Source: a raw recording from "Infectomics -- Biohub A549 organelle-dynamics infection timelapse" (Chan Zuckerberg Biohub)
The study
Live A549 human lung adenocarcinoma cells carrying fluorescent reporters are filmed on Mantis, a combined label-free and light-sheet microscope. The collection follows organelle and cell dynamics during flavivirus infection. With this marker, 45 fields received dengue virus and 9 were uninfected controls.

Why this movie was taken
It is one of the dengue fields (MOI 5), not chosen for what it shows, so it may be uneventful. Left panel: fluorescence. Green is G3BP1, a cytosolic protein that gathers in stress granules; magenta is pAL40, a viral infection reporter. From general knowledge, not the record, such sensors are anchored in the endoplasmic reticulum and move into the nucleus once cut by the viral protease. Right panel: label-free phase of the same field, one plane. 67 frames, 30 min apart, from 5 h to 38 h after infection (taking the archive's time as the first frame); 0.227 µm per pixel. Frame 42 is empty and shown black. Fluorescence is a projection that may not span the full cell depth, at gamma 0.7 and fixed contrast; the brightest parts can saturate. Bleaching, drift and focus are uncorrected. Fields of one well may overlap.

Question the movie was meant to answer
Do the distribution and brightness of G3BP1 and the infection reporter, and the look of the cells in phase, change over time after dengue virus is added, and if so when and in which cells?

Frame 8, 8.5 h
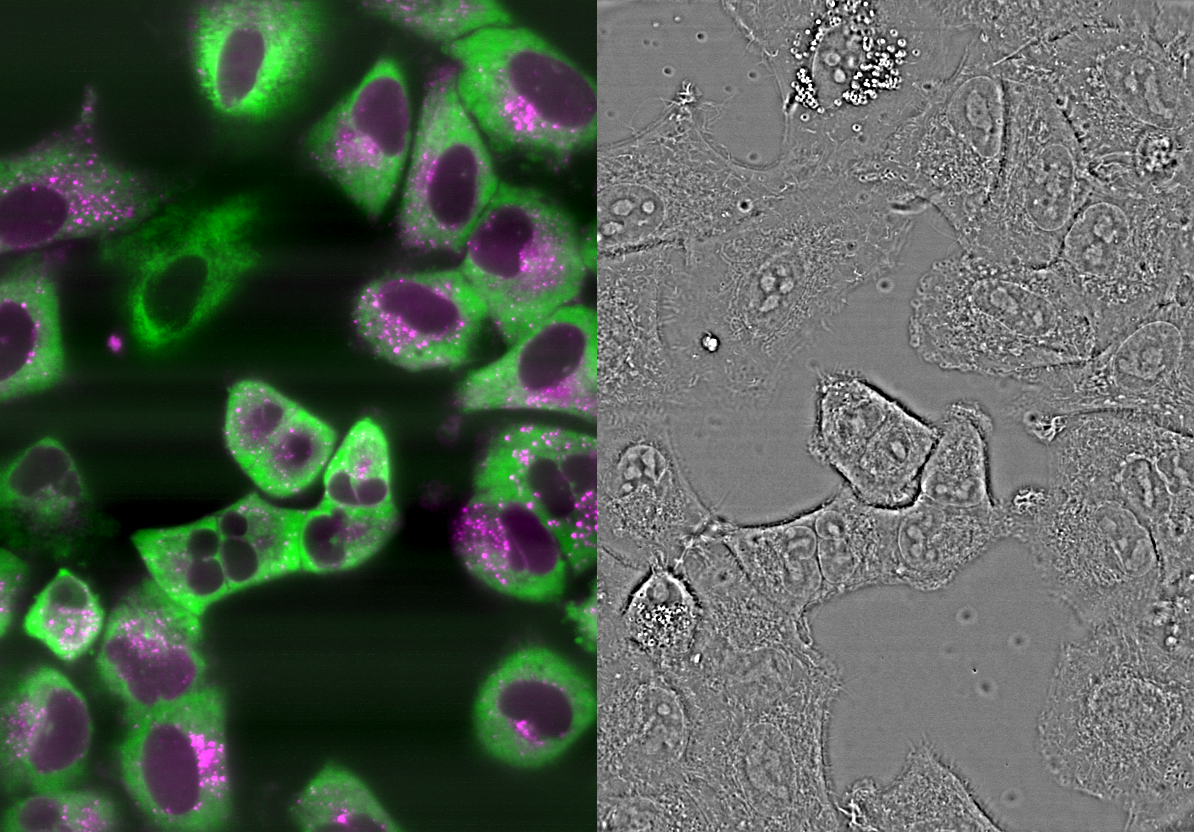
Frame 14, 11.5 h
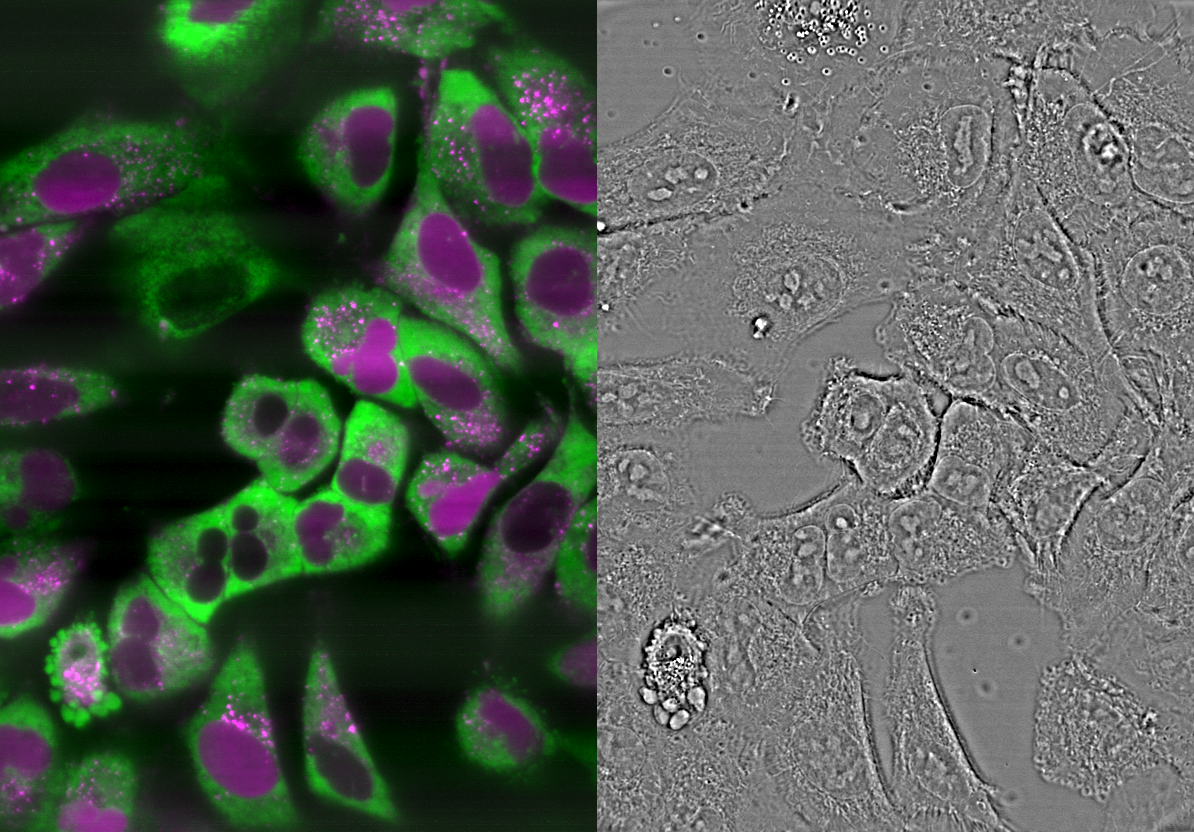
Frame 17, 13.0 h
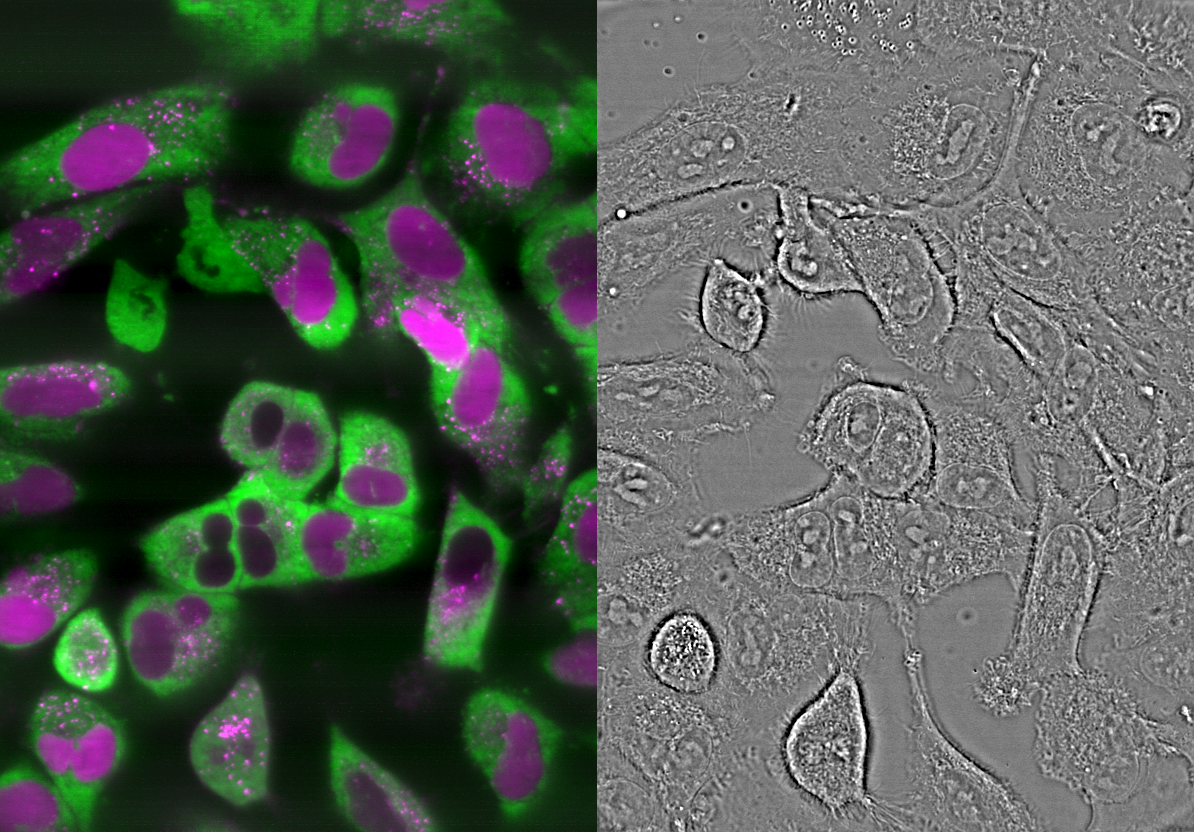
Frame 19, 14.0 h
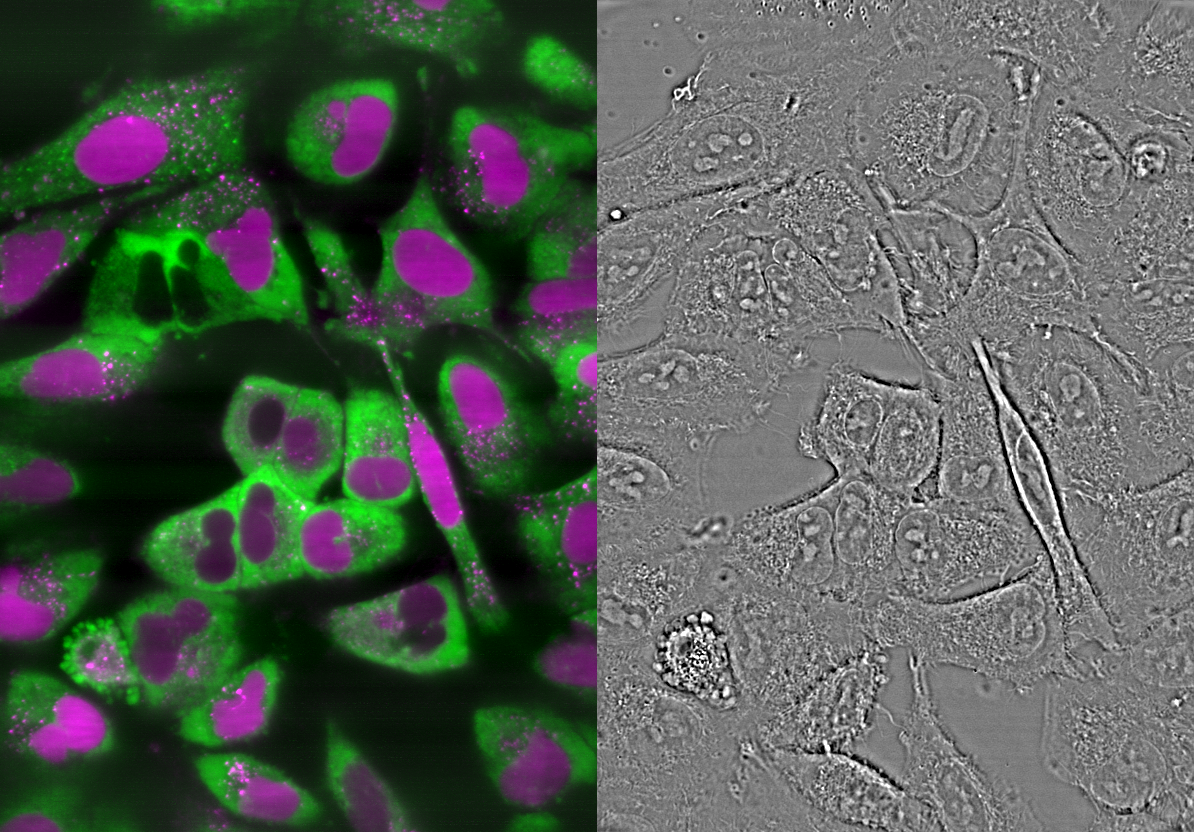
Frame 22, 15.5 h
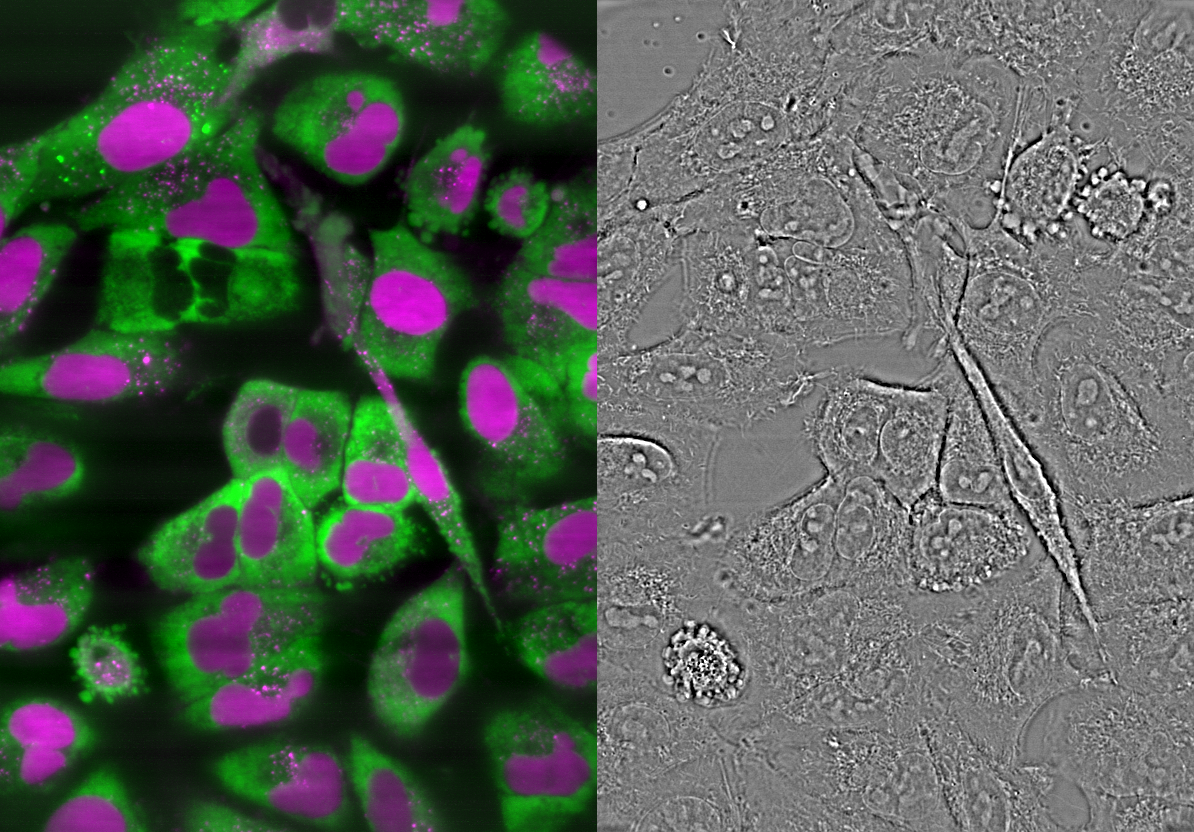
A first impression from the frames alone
A cell with a long-lasting line or fold in its nucleus is the one whose mitosis stalls and divides unevenly. Seen: at 6.5 h this small island cell shows two dark nuclear lobes. From about 7.5 h a thin bright line crosses its nucleus, and the line or a small mark at that site is visible again through about 15.5 h, at 20.5-22 h and at 26-28.5 h. By my tracing this is the teardrop cell that enters mitosis at 29.5 h, stays round about 3 h and yields very unequal daughters. Its right neighbour rounds at nearly the same time, also with a filled nucleus, and divides within about 1.5 h. Inference: the line could be a deep envelope fold or the boundary between two apposed nuclei. A binucleate or polyploid cell could have spindle or alignment faults, so the stall may come from a nuclear defect that predates the reporter rise rather than from dengue. The notes do not mention the line.

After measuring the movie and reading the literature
Nuclear crease does not reliably foretell stalled division
One dengue-exposed lung cell carried a crease in its nucleus for most of a day and then took about four hours to divide, but four other cells with creased or two-lobed nuclei, one of them uninfected, divided in about half an hour to an hour and a half, so a crease does not by itself lead to a slow division.

What cannot be tested comes first: there is no DNA or lamin stain, no z stack and no ploidy measure, and the stall is one event. The claim I keep is narrow: 0 of 4 other lobed, cleft or lined nuclei stalled, so such a shape is not sufficient for a long mitosis.

The reader saw a real structure. A small island cell shows two apposed nuclear lobes at frames 4-5, and from frame 6 a thin G3BP1-green bar inside one nuclear outline, recognisable in most frames to 49. Its ridge score was at least 9 in all 28 scored frames of 17-49, against 0.8-4.0 in two smooth nuclei. Tracking confirms that this is the later teardrop cell. Its mitosis is slow: nuclear content has mixed with the cytoplasm at 29.5 h and two bodies appear at 33.5 h, about 4 h. Very unequal daughters is only partly right: one daughter first appears as blebs near the edge of focus, yet both later hold reporter-filled nuclei.

The comparison cells: the neighbour, with a deep cleft, took about 1.5 h. A second island cell with a comparable line was round in one frame and two bodies in the next. A third, two-lobed for 30 h, took about 1 h. An uninfected cell with a line at frames 10-14 took about 1 h, though its line was gone by 15-17. Only two of these four match the teardrop's thin line closely. Uninfected fields contain many lobed nuclei, so the feature does not need dengue.

Against my reading: of 21 mitoses scored (11 here, 7 control, 3 in A3), the single stall fell in the lined or lobed group, 1 of 5 against 0 of 16. Chance alone would do that about one time in four (5/21), so a modest effect stays open. Mitosis detection was incomplete, and fold status was not scored blind.

The cause of the stall is untested. Dengue is reported to disturb centrosomes and spindle position in HeLa cells (PMC5303270), but the other 13 dengue-field mitoses scored took about 0.5-2 h, and one uninfected cell took about 2 h. Sporadic misalignment or culture stress fits as well.

Could the data form have produced it? The projection could place a strand above or below the nucleus, but the line opens into a rim cleft and moves with the nucleus. Loss of focus exaggerates the daughters' inequality and dims the cell at 55-57; phase shows one round body until 57. Half-hour sampling limits durations to about +/-0.5 h.

Nuclear folds are well described (PMC9243388). Verdict: line and slow mitosis confirmed; the link between them not supported.

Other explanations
(a) Nuclear or ploidy defect marked by the line helped cause the stall (the reader's): 1 of 5 lined/lobed cells stalled, 0 of 16 others; not a strong rule, weak effect open. About 0.12. (b) Dengue delays mitosis: the stalled cell is reporter-positive, but the 13 other mitoses scored in dengue fields (10 here, 3 in A3) lasted about 0.5-2 h, and an uninfected cell took about 2 h (A1_002001 frames 31-34). As main cause about 0.2. (c) Sporadic misalignment, late crowding, light dose or other culture stress: fits one event, untested. About 0.65. Separate checks on the observation: the line lies above or below the nucleus, about 0.1 (it opens into a rim cleft and moves with the nucleus for 40+ frames, but a projection cannot exclude it); loss of focus mimicking a long mitosis, about 0.05 (fluorescence fades at 55-57, but phase shows one round body until 57); tracking error, about 0.03.

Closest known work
PMC9243388 (opened), nearest: review of nuclear folds and nucleoplasmic reticulum, with clefts and double-membrane invaginations in many cell types. Same kind of structure; the passages read hold no test against mitotic duration. Left as new: only the small count here (0 of 4 comparison cells stalled), which is not a finding of general weight. PMC5303270 (opened): Zika, and DENV-2 in HeLa, increase centriolar foci and impair spindle positioning, by immunofluorescence; bears on rival (b), differs in cell line, and the passages read do not mention folded nuclei. PMC5180086 (not opened; abstract): Zika mitosis abnormalities in neural progenitors. PMC9066052 (not opened; abstract): membrane-ensheathed misaligned chromosomes delay mitosis, a possible virus-independent stall.

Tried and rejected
A disc detector in fluorescence failed on known mitoses. A phase-ring detector found the teardrop and neighbour but missed others (frames 21, 32, 40), so the list was topped up by eye in the main movie and is incomplete, especially elsewhere. Vacuolated or blebbing round cells (for example A3 frames 38-43) were left out as not mitotic from single-frame views and not followed; a stalled mitosis among them could have been missed. One control mitosis (A1_0001 frames 61-62) left a multi-lobed nucleus and its outcome is unclear. Green-channel ridge scoring was rejected because it called a smooth nucleus positive (10.4 median); that includes the value for the control line, which therefore rests on the eye. Reporter-channel masks separated smooth from lined nuclei. Fold status of the other 16 mitoses and fold frequency in infected versus control fields were not counted blind.

